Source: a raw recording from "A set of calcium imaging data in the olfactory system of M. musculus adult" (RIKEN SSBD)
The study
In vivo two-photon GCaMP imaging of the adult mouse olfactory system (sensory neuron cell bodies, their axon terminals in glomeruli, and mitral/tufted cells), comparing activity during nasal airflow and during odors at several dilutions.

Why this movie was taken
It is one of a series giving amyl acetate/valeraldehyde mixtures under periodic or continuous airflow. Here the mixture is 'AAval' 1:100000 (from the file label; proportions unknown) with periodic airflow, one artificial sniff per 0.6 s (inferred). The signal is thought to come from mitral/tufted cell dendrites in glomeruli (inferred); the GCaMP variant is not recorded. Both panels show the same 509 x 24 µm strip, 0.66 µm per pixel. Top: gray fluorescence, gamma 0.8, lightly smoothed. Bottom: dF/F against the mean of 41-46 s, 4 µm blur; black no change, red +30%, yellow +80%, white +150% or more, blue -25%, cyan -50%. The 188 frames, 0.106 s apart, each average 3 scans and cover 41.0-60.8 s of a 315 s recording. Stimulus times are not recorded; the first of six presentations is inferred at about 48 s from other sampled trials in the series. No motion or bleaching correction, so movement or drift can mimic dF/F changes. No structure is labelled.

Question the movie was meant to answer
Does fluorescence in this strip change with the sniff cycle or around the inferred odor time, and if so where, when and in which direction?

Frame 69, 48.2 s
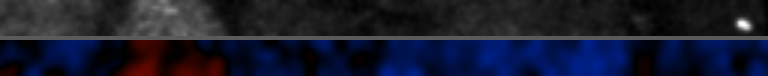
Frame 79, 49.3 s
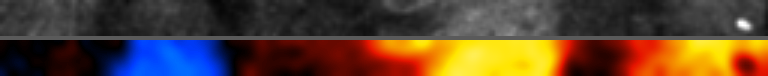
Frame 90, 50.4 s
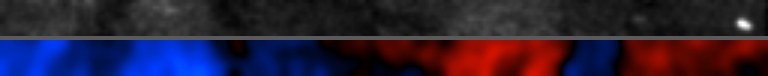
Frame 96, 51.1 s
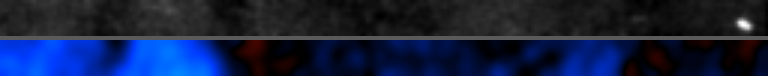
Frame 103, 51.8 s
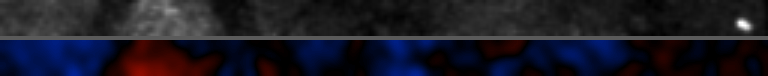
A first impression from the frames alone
Airflow following and odor responsiveness fall in different glomeruli. The complete patch follows every sniff with the largest swings, yet shows no visible excitation at the inferred odor time. The mid-strip and end domains barely follow the sniffs but rise by about +150% and +120% from 48.7 s. The cut-off patch does both. If airflow excites sensory neurons mechanically, sensitivity to flow and sensitivity to this odor may be separate properties of receptor types. The split is clear in this strip. The receptor explanation is inference, and axial movement could still contribute to the sniff swings.

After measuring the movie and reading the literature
Sniff-following and odor-responding glomeruli overlap, not separate
In one strip of mouse olfactory bulb, the patch that pulses most strongly with each artificial sniff shows no net rise to the odor, but all four patches that clearly respond to the odor also pulse with every sniff, so the two properties differ by degree and do not sort into separate patches.

Each glomerulus in the mouse olfactory bulb collects input from sensory neurons of one receptor type. The first reader saw airflow following and odor responding fall in different glomeruli. What cannot be tested here comes first: there is no calcium-insensitive channel, no filtered-air control, no sensory-axon recording of this field and no second strip or animal. The cause of the sniff signal and any role of receptors stay open.

Half of the claim stands. The complete patch has the largest sniff swings, about 23% sine amplitude in the movie's dF/F, and follows 24 of 24 held-out cycles in each periodic movie. Its mean does not rise to odor in 4 of 4 movies (z -1.2 to 0.9).

The other half fails. All four clearly odor-excited domains, including the mid-strip and end domains said barely to follow, also pulse in 24 of 24 held-out cycles in both periodic movies. Their swings are smaller, 9% and 5%, and the included detector offset shrinks them further in these dim domains. The strip holds one strong follower without net odor excitation, four domains that do both, and one bursting domain that hardly follows. That last domain is not a clean control: it follows weakly in movie 44 and may respond weakly to odor in two of four movies. Across columns the correlation between the two properties is weak, about -0.1 in absolute and -0.35 in fractional units, with effectively six domains.

Movement is an unlikely main cause. Lateral shift is a tenth of a pixel or so, timing differs between domains, and sniff amplitude drops sharply at a border. Against this, the bright spot varies 3.7% with the sniff, texture differs very slightly between peak and trough, and the loss of pulsing in continuous flow would also follow from pressure-driven movement. Spread light could supply some of the mid-strip signal, because its timing is close to that of the adjoining flank. The complete patch's swings shrink a little during odor, so inhibition is possible. Averaging of scans cannot create the ranking; baseline brightness partly does.

Glomerulus-specific airflow responses are known. The nearest paper I opened, PMC13116878, reviews airflow responses in about half of glomeruli with varying amplitude at the axon level, and in 80% at the mitral-cell level. The probable source, Iwata and colleagues 2017, could not be read. What is left as new is only the pairing of the two properties in six domains of one strip. A strongly flow-driven glomerulus that ignores one dilute mixture is what odor tuning alone predicts. This is an ordinary example, overstated in one respect.

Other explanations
1. Movement makes the main sniff swings: about 0.08. For: no reference channel; the bright spot varies 3.7% with the sniff; texture correlation between peak and trough (0.96-0.97) is slightly below that within peaks or within troughs (0.98-0.99); movement from pulsed pressure would also stop in continuous flow. Against: lateral shift 0.13 px or less; unequal timing and a sharp border; a domain that does not follow in the main movie, though it follows weakly in movie 44. The spot's 2.9 gray swing is close to the 2.2 gray of the domain around it, so it may be background added to the spot.

2. Trace odor carried by pulsed air: about 0.25 for at least part. Nothing in these movies separates it from mechanics.

3. Spread light or common neuropil gives mid and end their sniff signal: about 0.2. For: dark gaps are modulated too; mid differs from the adjoining flank by only 32 ms in one movie and -7 ms in the other. Against: mid lags the complete and cut-off patches by about 80 and 60 ms, and the domain nearest the complete patch hardly follows.

4. Inhibition hides odor input to the complete patch: about 0.25. For: somewhat smaller sniff swings during odor in both periodic movies. Against: no net fall in mean (z -1.2, -0.5) and no rise or fall in continuous flow (z 0.9, 0.7).

5. Baseline brightness inflates the ranking: partly true. Sniff amplitude tracks baseline across columns (rho 0.83-0.89). The complete-to-mid ratio is about 4 in absolute units, 2.6 in movie dF/F and 1.9 with the pedestal removed.

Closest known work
PMC13116878 (opened), nearest that I opened: a mouse glomerular basal-activity map partly driven by airflow, with a discussion of airflow amplitudes that vary between glomeruli and are possibly receptor-specific. Same: glomerulus-specific airflow drive. Differs: slow basal activity; no per-glomerulus comparison with odor amplitude in the passages read. Left as new: only the domain-by-domain pairing in this one strip.

PMC7378796 (opened): sniff-locking in 90-100% of sensory-axon glomeruli under anesthesia, and in mitral/tufted cells. Same: most units lock. Differs: natural breathing; no plot of locking against odor size in the passages read.

PMC8691435 (opened): honeybee glomeruli carry superimposed mechanosensory and odor codes. Differs: insect, different receptors.

Not readable: Iwata 2017, closest and probably the source; Grosmaitre 2007 (PMC2227320); Connelly 2015 (PMC4299258).

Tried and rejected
Odor-only domains: none found (0 of 4). A negative correlation across the strip: not established with six domains. The spontaneous domain as a clean non-following control: withdrawn, since it follows weakly in movie 44 (22 of 24 cycles). Phase shift of the complete patch during odor: none (6 and 0 degrees); mid advances 24 and 29 degrees, but fitted on a large transient, so not pursued.

Could processing make this? Averaging three scans lowers a 1.67 Hz sine by 5% in every domain equally, so it cannot create the ranking. The 24 um strip is an excerpt that cuts domains, so border domains may be incomplete. The 4 um blur mixes signal across borders. The included detector offset shrinks dF/F most in dim domains, which helped make mid and end look still. Only the first of six presentations is in each movie, so reliability across presentations is untested. No per-glomerulus plot of flow against odor amplitude was found in ten searches and the papers opened.

